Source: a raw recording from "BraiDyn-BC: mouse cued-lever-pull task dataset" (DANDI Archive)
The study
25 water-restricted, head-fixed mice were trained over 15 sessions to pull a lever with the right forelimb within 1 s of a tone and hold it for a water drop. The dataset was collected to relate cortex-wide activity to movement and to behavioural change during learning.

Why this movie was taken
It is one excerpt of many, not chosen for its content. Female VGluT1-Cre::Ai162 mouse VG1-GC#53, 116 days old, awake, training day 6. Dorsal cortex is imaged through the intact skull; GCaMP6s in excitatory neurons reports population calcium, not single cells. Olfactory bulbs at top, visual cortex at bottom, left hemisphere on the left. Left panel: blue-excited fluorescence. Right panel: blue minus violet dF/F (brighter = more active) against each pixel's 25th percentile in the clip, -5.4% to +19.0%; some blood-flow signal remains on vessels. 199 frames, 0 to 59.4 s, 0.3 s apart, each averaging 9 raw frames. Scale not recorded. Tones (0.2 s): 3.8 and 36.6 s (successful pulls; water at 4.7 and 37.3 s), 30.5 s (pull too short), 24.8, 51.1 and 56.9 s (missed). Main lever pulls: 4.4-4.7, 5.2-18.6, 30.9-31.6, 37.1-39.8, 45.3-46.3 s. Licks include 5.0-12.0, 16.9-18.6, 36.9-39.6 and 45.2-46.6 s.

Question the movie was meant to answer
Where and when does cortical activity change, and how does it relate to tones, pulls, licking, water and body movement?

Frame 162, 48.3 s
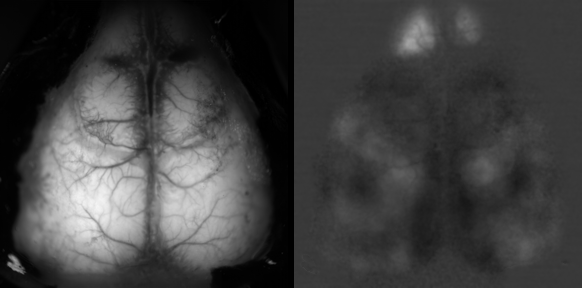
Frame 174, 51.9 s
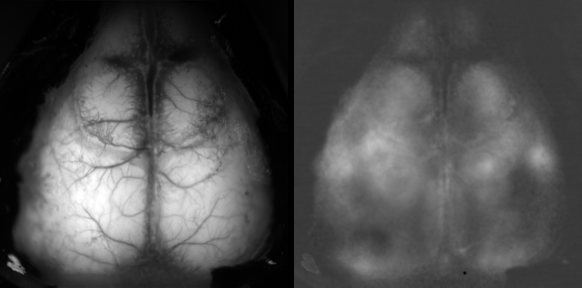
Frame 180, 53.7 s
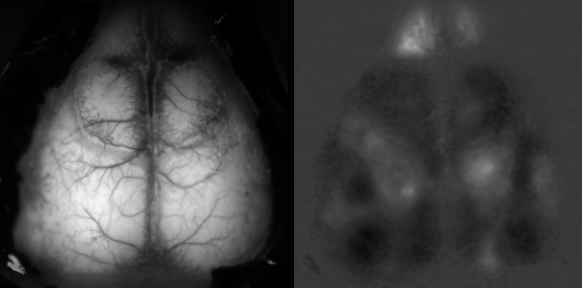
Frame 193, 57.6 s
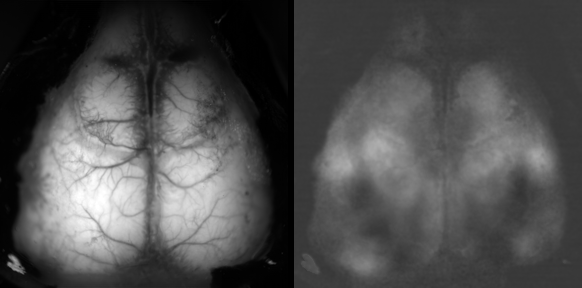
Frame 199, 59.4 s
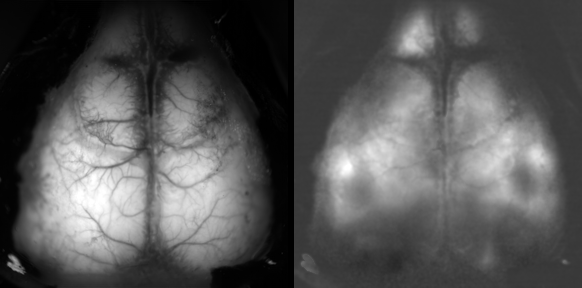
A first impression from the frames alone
Retrosplenial cortex stays up or rises first while lateral cortex is in a deep trough. At 50.7 s both retrosplenial bands stand out beside a deep lateral trough, before the tone at 51.1 s. The midline is again spared at 55.8 s and rises by 56.4 s, before the tone at 56.9 s. The same layout occurs at 3.3 s before the first tone, and a weaker retrosplenial lead precedes licking at 16.5 to 16.8 s. It may be a route out of a low state, such as an arousal or preparation signal. The spared zone could also match the medial arterial territory, since in mice medial cortex is supplied differently from lateral cortex. That alternative would make the map partly vascular.

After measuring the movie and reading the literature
Midline cortex sometimes brightens alone in quiet moments
In a few quiet moments a paired strip along the midline of a waiting mouse's cortex brightened while its sides were dim, but this was no commoner than chance overlap and did not predict the next cortex-wide surge.

The claim's biology, a retrosplenial route out of a low state, failed its available tests; cause could not be tested without eye, pupil and face video or an atlas.

What is seen: in the displayed signal, 3 of 3 named trough events show paired midline bands above baseline with somatosensory cortex below it. At 3.3, 50.7 and 56.4 s retrosplenial cortex stood at about +4, +2 and +4%, somatosensory cortex at -2 to -5%. The bands lie beside the sinus.

I recovered blue fluorescence from the left panel and estimated violet by difference. Violet in retrosplenial cortex barely moved at those moments, so its rises are in blue. Over five awake movies 28 of 30 retrosplenial rises during somatosensory lows were carried by blue. The lateral side is less secure. Only 2 of 3 events survive in blue alone and after regression. At 3.3 s lateral violet had risen by nearly 5%, and blue somatosensory signal was already above baseline; that step also included motor, visual and somatosensory cortex.

The midline did not simply stay up. It dipped to about -2.8% and ranked below its median during somatosensory lows. Most tellingly, frames with retrosplenial high and somatosensory low were no more common than when one trace was shifted in time: 13 against 12.7 in the main movie, and fewer than shifted in all five others. The areas mostly rise together. Sustained opposition occurred in 1 of 4 other awake movies, and in 1 frame of the same mouse on day 13. Selected maps in a check look alike because they were selected.

As a lead it also fails. Of 30 rises, 11 were followed by a surge within 1.2 s, about 13 expected; in the main movie 3 of 7 at chance 0.5. Retrosplenial signal was falling on average before surges in three mice or sessions. Pre-tone rises were not unusual against shifted tone times (p 0.06 to 0.58). One movie had 5 of 5, and the 3-4 s interval would allow anticipation, so a small mouse-specific effect remains possible.

I conclude that brief retrosplenial calcium rises, probably neural, coincided with somatosensory lows, two real and one largely a correction effect. Whether eye, visual, arousal or spontaneous activity causes them is untested. The source passages do not report this, though they say lateral agranular retrosplenial activity tracks the pupil. The nearest work opened already describes a retrosplenial-visual network opposed to motor cortex across sleep and waking. What remains new is a handful of examples.

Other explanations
1. Arousal or preparation route out of a low state (about 0.1).
For: in 3 of 3 chosen events RSC was raised before the tone; main-movie mean RSC change before 8 surges +1.42 against +0.71 in low-SSp frames (sd 2.0); RSC-first asymmetry of frame changes (0.41 against 0.08); other5 has 5 of 5 bursts followed by a surge; the 3-4 s random interval allows anticipation.
Against: 11 of 30 bursts followed by a surge within 1.2 s, about 13 expected; main 3 of 7, chance 0.5; RSC change before surges negative in other6 (-2.97), other2 (-2.49) and other5 (-0.80); pre-tone rise p = 0.44, 0.21, 0.062, 0.58, 0.24. The same RSC-first asymmetry occurs under anaesthesia (0.59 against 0.43), so it is not specific. Few events: a weak or mouse-specific lead is not excluded.

2. Vascular territory or correction as the main cause (about 0.12).
For: violet rises laterally by up to about 5% with little medial change; trough 1 vanishes in blue and in regression; in other3 the one RSC burst is half violet (+2.6 of +5.2 blue).
Against: 2 of 3 events survive zero violet weight and regression; RSC rises are blue in 28 of 30. The band is narrow, peaking about 13-21 px and falling by about 29-37 px from the midline, but no atlas or arterial map was used, so the border test is unfinished.

3. Sinus or motion artefact (about 0.03). Against: paired bands beside the sinus and brighter than it (sinus +2.4 at 3.3 s).

Ripple-coupled, visual or eye-movement events are possible causes inside the main account; untestable here.

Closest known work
Nearest: PMC9653484 (opened in part), wide-field calcium across sleep and waking. Same: it names retrosplenial and visual cortex as a medial network modulated oppositely to motor cortex, and says quiet and active wakefulness differ. Differs: state averages, strongest in REM sleep. Left as new: only individual second-long examples in a waiting mouse, without excess opposition.
Others opened in part:
PMC9671502: activity before self-initiated lever pulls, limb cortex most informative; no retrosplenial-first trough exit in passages read.
PMC12894671: 5-Hz bouts shared by visual and retrosplenial cortex; too fast for 0.3 s frames.
PMC11116703: retrosplenial components prevail in deep anaesthesia.
PMC9876570: retrosplenial voltage and glutamate around awake ripples.
PMC10120783: retrosplenial connectivity in locomotion.
PMC13313688: retrosplenial first for context after a whisker stimulus.
PMC7758730: pre-trial low-frequency power by area.
PMC8385384: no match for retrosplenial.
Alternating medial and lateral modules are recalled from memory; that paper was not found here, so it is only a lead.

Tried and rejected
Measurements that went against my own first reading: opposition count against shifted traces removed the claim of opposed or partly independent modules; authors-style regression without their filter removed the 3.3 s event; my call that the map recurs in 3 of 4 movies rested on frames selected for it and is now replaced by strict counts. The anaesthesia contrast (r = 0.90 against 0.57) is only one movie, and other3, awake, has r = 0.88, so I no longer use it as support.
Also tried: violet recovery from the left panel; violet-weight sweep; surge-triggered change, burst-followed rate and tone shift test.
The burst detector found the main events at 50.4 and 56.1 s; it marked the first at 3.6, not 3.3 s.
Could processing have produced it? Single-minute excerpts chosen without regard to content, but the three events were picked by eye. The 25th-percentile baseline per pixel makes 'above' and 'below' relative. 1:1 violet subtraction deepened lateral troughs and largely made the first. 0.3 s averaging hides order below one frame. Contrast scaling and black clipping exaggerate the look. None of these makes the blue RSC rises.

